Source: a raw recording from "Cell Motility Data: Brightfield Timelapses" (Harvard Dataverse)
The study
Human lung fibroblasts (CCL-151) were embedded in 3D light-crosslinked PEG-peptide hydrogels carrying the RGDS adhesion peptide, with 0 or 10 mM of a self-assembling collagen-mimetic peptide linker (CMP1a), to test how the matrix affects cell motility.

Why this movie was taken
It is one of a set covering three gels per condition and two fields per gel, collected in one session to measure motility. This is the 0 mM control, gel 3, field 2, at 37 C and 5% CO2. It was not chosen for any event and may be uneventful. Grey is transmitted light (laser-scanned brightfield, 10x/0.3); there is no fluorescent marker. Single panel, 512 x 512 pixels, 1.248 µm per pixel (639 µm wide). 25 frames, 30 min apart, 0 to 12 h (about 24 to 36 h after encapsulation). No stimulus is recorded. One fixed focal plane was taken from a z-stack, so cells above or below it are blurred. Gel or stage drift is not corrected and focus can drift; motion shared by all objects is not migration. Background brightness can be uneven and change.

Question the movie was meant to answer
Do cells in the gel without collagen-mimetic peptide move or change shape over 12 h, and if so, how?

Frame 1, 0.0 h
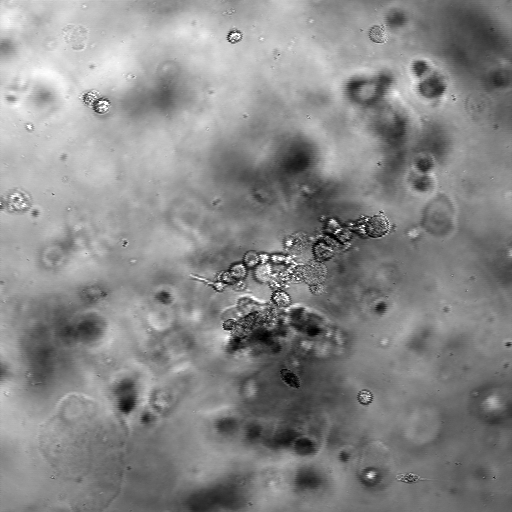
Human lung fibroblasts are held in a synthetic PEG-peptide gel, where every shape change must be made against a surrounding polymer mesh. Fibroblasts normally grip RGDS through integrins, push out protrusions by actin polymerisation and pull the body forward with myosin. In 3D they must also make room, by cutting crosslinks with proteases (if this network is cleavable), deforming the mesh or using existing gaps. This control lacks the collagen-mimetic peptide, so it tests what the cells manage in the base gel over 12 h.

About a day after encapsulation, most in-focus cells are still rounded, singly, in pairs or packed into a branching central aggregate, so confinement or weak adhesion probably limits spreading. Some of the coarsely granular cells may be stressed or dying, but without a viability marker a still image cannot separate them from healthy unspread cells. A few cells appear polarised: a small spindle low in the field carries fine processes at its ends, and a thin, straight process juts from one tip of the aggregate. The aggregate probably reflects cells clumped at encapsulation, though local migration could also have gathered them. These protruding cells are the likeliest to move; dark blurred cells at other depths cannot be judged.

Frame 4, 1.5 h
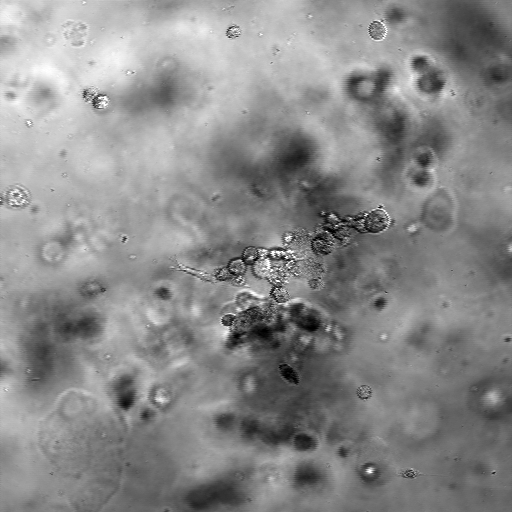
The gel does permit active protrusion: the process at the tip of the aggregate grows about 25 µm outward, after allowing for the drift shared by all the cells. Advance is fastest in the first half hour, then slows to roughly 6 to 8 µm per half hour, and its tip becomes frayed and forked by 1.0 to 1.5 h. At 0.5 to 1.0 h the other end of the process shows as a short fork and then a blunt end lying just outside the rounded neighbour, so the process is probably an elongated cell in its own right, touching the aggregate, and not an arm of the rounded cell. That rear end shifts far less than the tip, so this is mainly elongation. Actin polymerisation probably drives the tip, with integrin grip on RGDS holding what it gains; the fork could be small branches probing the mesh for a path. Whether proteases or an existing gap make room cannot be seen.

The small spindle low in the field looks more compact while its fine process stays in place, though focus may contribute, and its body has not clearly migrated. The rounded cells keep their places relative to one another, so protrusion is confined to a few cells.

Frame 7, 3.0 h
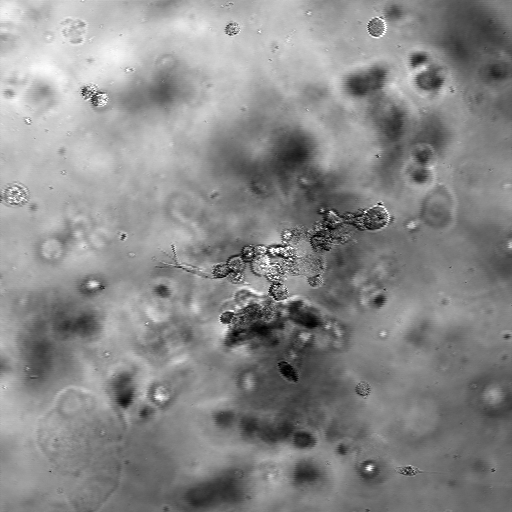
The protruding cell at the aggregate's tip is now branching as well as lengthening. The frayed end has resolved into a clear fork, with a side branch visible from 2.0 h and both main arms longer by 3.0 h; a fainter third branch points out between them. After drift correction, the forward arm has gained roughly 15 to 20 µm and the side arm about 10 to 15 µm, while the fork moves little. The shaft looks thinner toward its rear, so the cell may be drawing its own material forward into the arms as actin extends the tips. Maintaining several arms would let it probe competing paths, but its rear end remains against the rounded cells of the cluster, so it has not moved off.

The small spindle low in the field lengthens slightly and keeps its fine process, so its earlier compaction was temporary or partly focus. On the other arm of the aggregate, one rounded cell loses its outline and turns pale and coarsely granular from 2.5 h while the end cell stays sharp; it could be dying or slipping out of plane. Most other rounded cells stay put.

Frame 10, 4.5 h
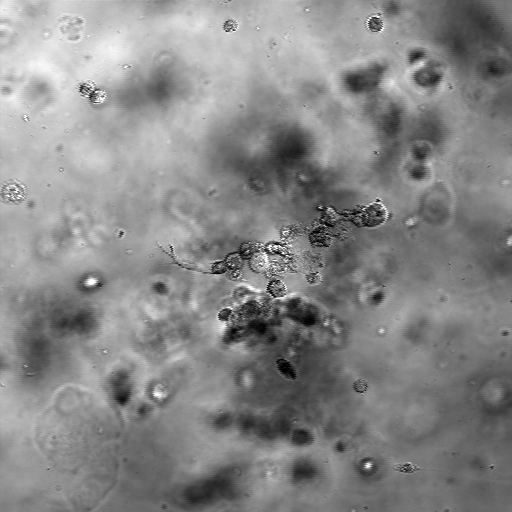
The protruding cell at the aggregate's tip has stopped simply lengthening and is now steering. Its forward arm persists as a thin straight strand to 4.0 h and by 4.5 h has shrunk to a short stub at the fork. The side arm and the fainter middle branch, already present at 3.0 h, remain, so together they look like a new fork into which the shaft now curves. Drift-corrected, the leading end gains little reach. The arms coexist at 3.5 and 4.0 h, so the forward arm did not swing round into the new direction; it probably lost its grip and retracted, or thinned out of sight, while growth continued in the middle branch. This supports the earlier idea that the arms probe competing routes. The rear tapers to a thin tail running to the rounded cell at the cluster's end, and that tail has not let go.

In the opposite arm, the pale granular cell stays diffuse without a sharp outline, which favours breakdown, though a slight focus shift by 4.5 h could contribute. The small spindle and most rounded cells move only with the shared drift.

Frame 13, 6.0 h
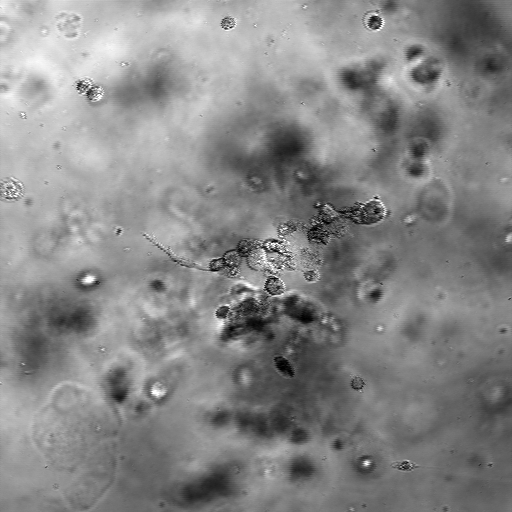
The protruding cell at the aggregate's tip has settled on one route and is extending again. At 4.5 h its process ended in two short branches; the outer one then lengthens, splitting briefly at its tip at 5.0 h, while the inner shrinks to a short stub that stays in place, leaving one nearly unbranched process at 6.0 h. After drift correction, the tip gains roughly 15 to 20 µm, nearly all by 5.5 h, and then slows. This repeats the earlier cycle of branching, losing one arm and extending the other, which supports the probing idea. Probably the surviving branch held better integrin grip or met less mesh resistance, so actin growth concentrated there; alternatively, the inner branch tilted out of the focal plane.

The rear remains tethered beside the cluster as a thin tail, so the cell stretches between a moving front and a fixed rear and protrusion still has not become migration; myosin pulling may be too weak, or the rear adhesions too strong, to free it. The small spindle keeps its fine process without clear advance, and the rounded cells mostly move with the shared drift.

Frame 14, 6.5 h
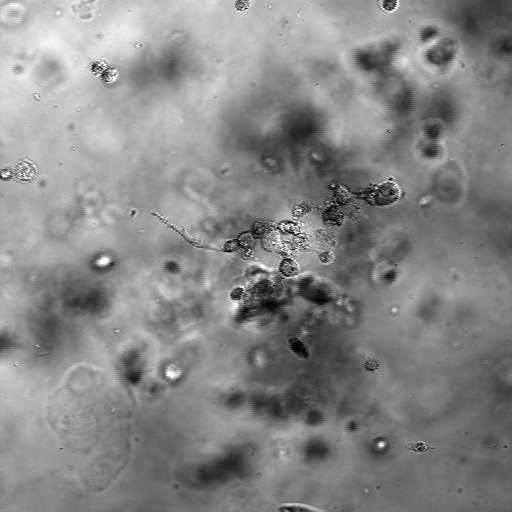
The protruding cell keeps extending along the single route it settled on. Relative to the rounded cells and nearby particles, its tip gains about 8 to 9 µm in this half hour, while the bend in the shaft and the tail at the cluster hardly move. Growth is therefore concentrated in the outer part, so the slowing at 6.0 h was a pause, not a stop. Actin polymerisation probably still drives the tip, with adhesions along the shaft holding what it gains. No clear new fork has formed; only short stubs mark where the two lost arms left the shaft near the bend. The tail still does not release, so this remains elongation without migration.

The whole population, including blurred cells at other depths, shifts together by about 30 µm, so the gel or stage has moved; the cells newly seen at the field edges were carried in by that shift. The small spindle, the end cell of the opposite arm and its pale granular neighbour otherwise show no clear change.

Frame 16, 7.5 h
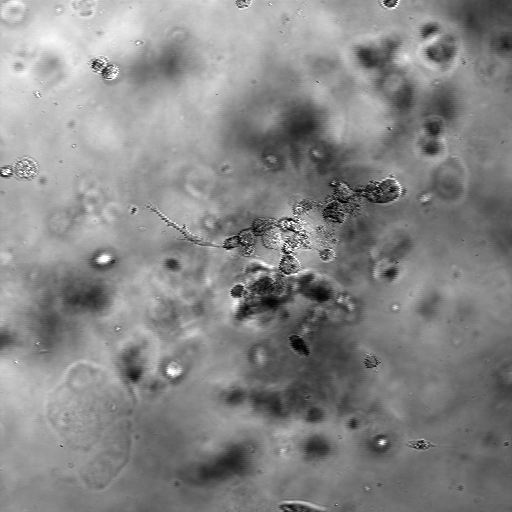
The protruding cell keeps extending but slows and turns. After drift correction, its tip gains roughly 5 µm in each half hour, angling more steeply away from the old axis, and at 7.5 h it ends in two short prongs. A fine side strand beside the bend is longer by 7.5 h; it leaves the shaft where the forward arm was lost, so that site may be protruding again. Of the spikes along the shaft, the one just beyond the bend is the persisting stub of the inner branch, while a smaller one on the opposite side is newly clear. The cell is probably sampling the mesh again at its tip as it slows, echoing its earlier pauses. At its tail, the rounded end cell of the cluster is elongated and angular toward the shaft, perhaps pulled by tension along it.

Just below the centre of the aggregate, a rounded cell becomes pear-shaped, tapering into the cells above. Cell-cell adhesion and contraction could draw out that neck, or the cell may be spreading along its neighbour. The isolated granular cell lower down gains an irregular, spiky edge, which could be short protrusions or deterioration. The small spindle stays put.

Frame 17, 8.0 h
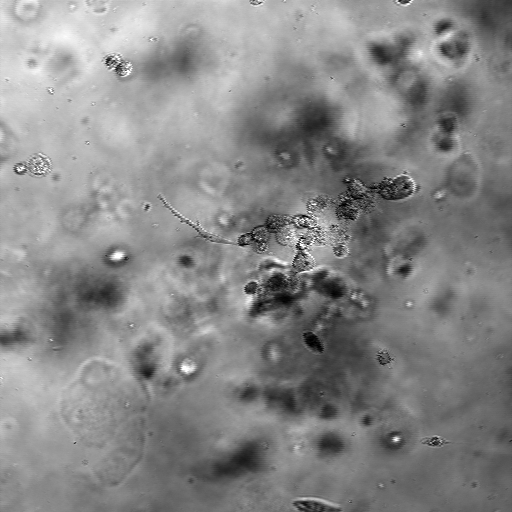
The protruding cell speeds up again after its slowdown. After removing the shift shared by the whole gel, its tip gains roughly 8 to 9 µm and continues in the steeper direction it took at 7.5 h, while the bend in the shaft hardly moves. The two prongs at the tip have given way to a single end, so actin growth has probably returned to one direction. The side strand beside the bend has shortened to a stub but is still there, and the small spikes along the shaft keep their places in the gel; they may mark lasting adhesions or remnants of old arms. The tail still runs to the end cell of the cluster.

The pear-shaped cell below the aggregate becomes more triangular: its neck stays attached to the cells above, while its lower edge broadens and draws out into corners. The new corners favour active spreading, probably at fresh adhesions to gel or neighbours, over simple stretching of the neck. The small spindle stays put. The isolated spiky cell shows no clear breakdown; its body shifts about 2 µm in this half hour, so it may be starting to creep.

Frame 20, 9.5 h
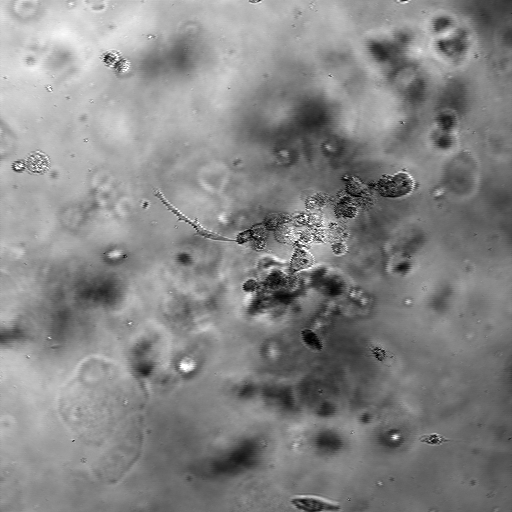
The protruding cell has nearly stalled. After drift correction, its tip gains only about 4 to 6 µm in 1.5 h, most of it by 9.0 h, compared with about 8 µm in the half hour before. As it slows, the tip frays and by 9.5 h ends in two short prongs, repeating the earlier pattern of splitting when advance falters, probably because growth spreads to several sites when the tip meets resistance or loses grip. The short stubs near the bend persist where they were. The tail still holds at the cluster.

Below the aggregate, the triangular cell keeps its upper neck but draws one lower corner toward the clump beneath while its opposite side rounds out. This continued reshaping fits active spreading, perhaps along its neighbours. The end cell of the opposite arm is now an elongated body about 45 µm long, its border with the granular material beside it no longer distinct.

The isolated spiky cell changes most clearly: its body creeps about 5 to 6 µm, with a thin process about 15 µm long pointing ahead at 9.0 h, and leaves a faint round outline exposed behind it. A process ahead and a trace behind favour active movement over shrinkage or blebbing in a dying cell, although viability was not tested. The small spindle stays put.

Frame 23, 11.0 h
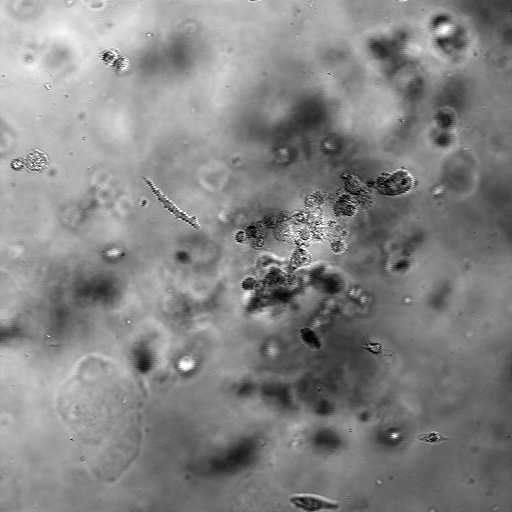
The protruding cell breaks free of the aggregate and migrates. After drift correction, its tip first surges about 11 to 15 µm by 10.0 h, while a thin, faint tail still reaches the cluster. By 10.5 h the tail has withdrawn and the thicker rear has jumped about 25 µm forward; by 11.0 h it has advanced roughly another 11 µm, outpacing the tip, leaving a compact spindle about 95 µm long. Probably forward pull weakened the rear adhesions and myosin drew the tail in. The end cell at the cluster rounds up and stays behind, consistent with released tension and with its being a separate neighbour. A small hook beside the rear marks the old stub of the inner branch, still fixed in the gel as the body draws past. A severed, nucleus-free fragment cannot be excluded, since no nucleus is resolved.

The isolated spiky cell advances about 8 µm, with fine processes ahead and the round outline left behind, which again favours motility over dying. The triangular cell below the aggregate narrows again; the small spindle stays put.

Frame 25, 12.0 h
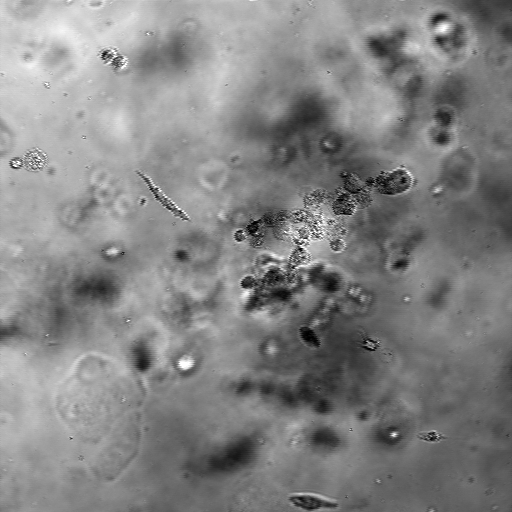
The freed cell keeps migrating away from the aggregate, now as one coordinated body. After drift correction, its tip advances steadily, about 4 to 5 µm per half hour. Its rear gains roughly 11 µm by 11.5 h but only about 3 µm by 12.0 h, losing its small hook and shortening the spindle to about 90 µm. The rear probably let go of a last adhesion and recoiled under myosin tension, then fell into step with the actin-driven tip. Sustained travel favours a whole cell: fibroblasts without a nucleus can crawl on surfaces, but the nucleus was needed for 3D migration in earlier work [PMC7500557].

The isolated spiky cell advances about 4 µm, mostly after 11.5 h, and keeps several fine processes fanned out ahead. The faint outline behind it stays fixed in the gel, so it is probably shed membrane, or the wall of a pocket the cell has left, supporting motility over dying.

The small spindle and rounded cells stay put. Without the collagen-mimetic peptide, the gel thus permits migration, but only a few in-focus cells achieve it in 12 h.

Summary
Fibroblasts in this gel probably move by coupling actin-driven protrusion, integrin grip on RGDS and myosin contraction against the confining polymer; none of these was labelled. Most in-focus cells stay rounded and move only with the gel. One elongated cell, its rear lodged against the aggregate's tip, lengthens from 0 h, branches by 1.5 to 3.0 h, loses its original forward arm by 4.5 h and settles on one of the two remaining branches by 6.0 h. It then advances in bursts and nearly stalls by 9.5 h, still tethered by a thin tail. The tip surges by 10.0 h, the tail withdraws by 10.5 h, and the cell travels freely to 12.0 h as a spindle about 90 µm long. Its tip ends about 120 µm from its starting point, after drift correction. A rounded cell below the aggregate becomes pear-shaped at 7.5 h and triangular at 8.0 h, then narrows by 11.0 h. An isolated granular cell turns spiky by 7.5 h and creeps roughly 20 µm in all, mostly after 8.0 h, leaving an outline behind.

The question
Yes: without the collagen-mimetic peptide, some cells change shape and at least two in-focus cells translocate, but most do not. The clearest case is the tip cell: it is tethered at 9.5 h and separated from the cluster by about 60 µm at 12.0 h. The isolated spiky cell is the second, seen by comparing 6.5, 9.5 and 12.0 h. The small spindle is polarised throughout yet barely moves. The movie answers whether and in what manner clearly, but how commonly only partly: two other control fields hold more spindle-shaped cells, a single focal plane misses motion in depth, viability is unknown, and the tip cell could be a nucleus-free fragment, though that is unlikely. It cannot show the peptide's effect or whether proteolysis made room; in a comparable cleavable PEG gel, tumour-derived fibrosarcoma cells could not migrate without proteases [PMC3857815].

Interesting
1. The tip cell tends to fray or split at its leading end as it slows (1.5 to 3.0, 7.5 and 9.0 to 9.5 h), then extends as one process. One lost arm leaves a stub that stays fixed in the gel from 5.0 to 11.0 h while the cell slides past. This could be a search for weaker mesh or better grip, with stubs marking lasting adhesions. Moderately sure, from one cell; a brief split at 5.0 h came during advance. Test with labelled actin and adhesions, minute-scale z-stacks and gels of varied stiffness or degradability.

2. The spiky cell leaves a faint round outline where it originally sat (clear from 9.5 to 12.0 h). This could be shed membrane, or the wall of a pocket it vacated. The outline is clear, and a similar one lies beside a spiky cell in another control field; its nature is uncertain. Test with a membrane dye and a fluorescently labelled gel, with and without protease inhibitors.

3. The end cell of the aggregate's opposite arm changes gradually from round at 0 h (about 29 µm) to elongated by 9.5 h (about 45 µm), beside granular neighbours that seem to degrade. It may be spreading over them, engulfing debris or merging with a neighbour. Low confidence, since focus and overlap could contribute. Test with two-colour cell mixtures, a nuclear marker and a viability dye.

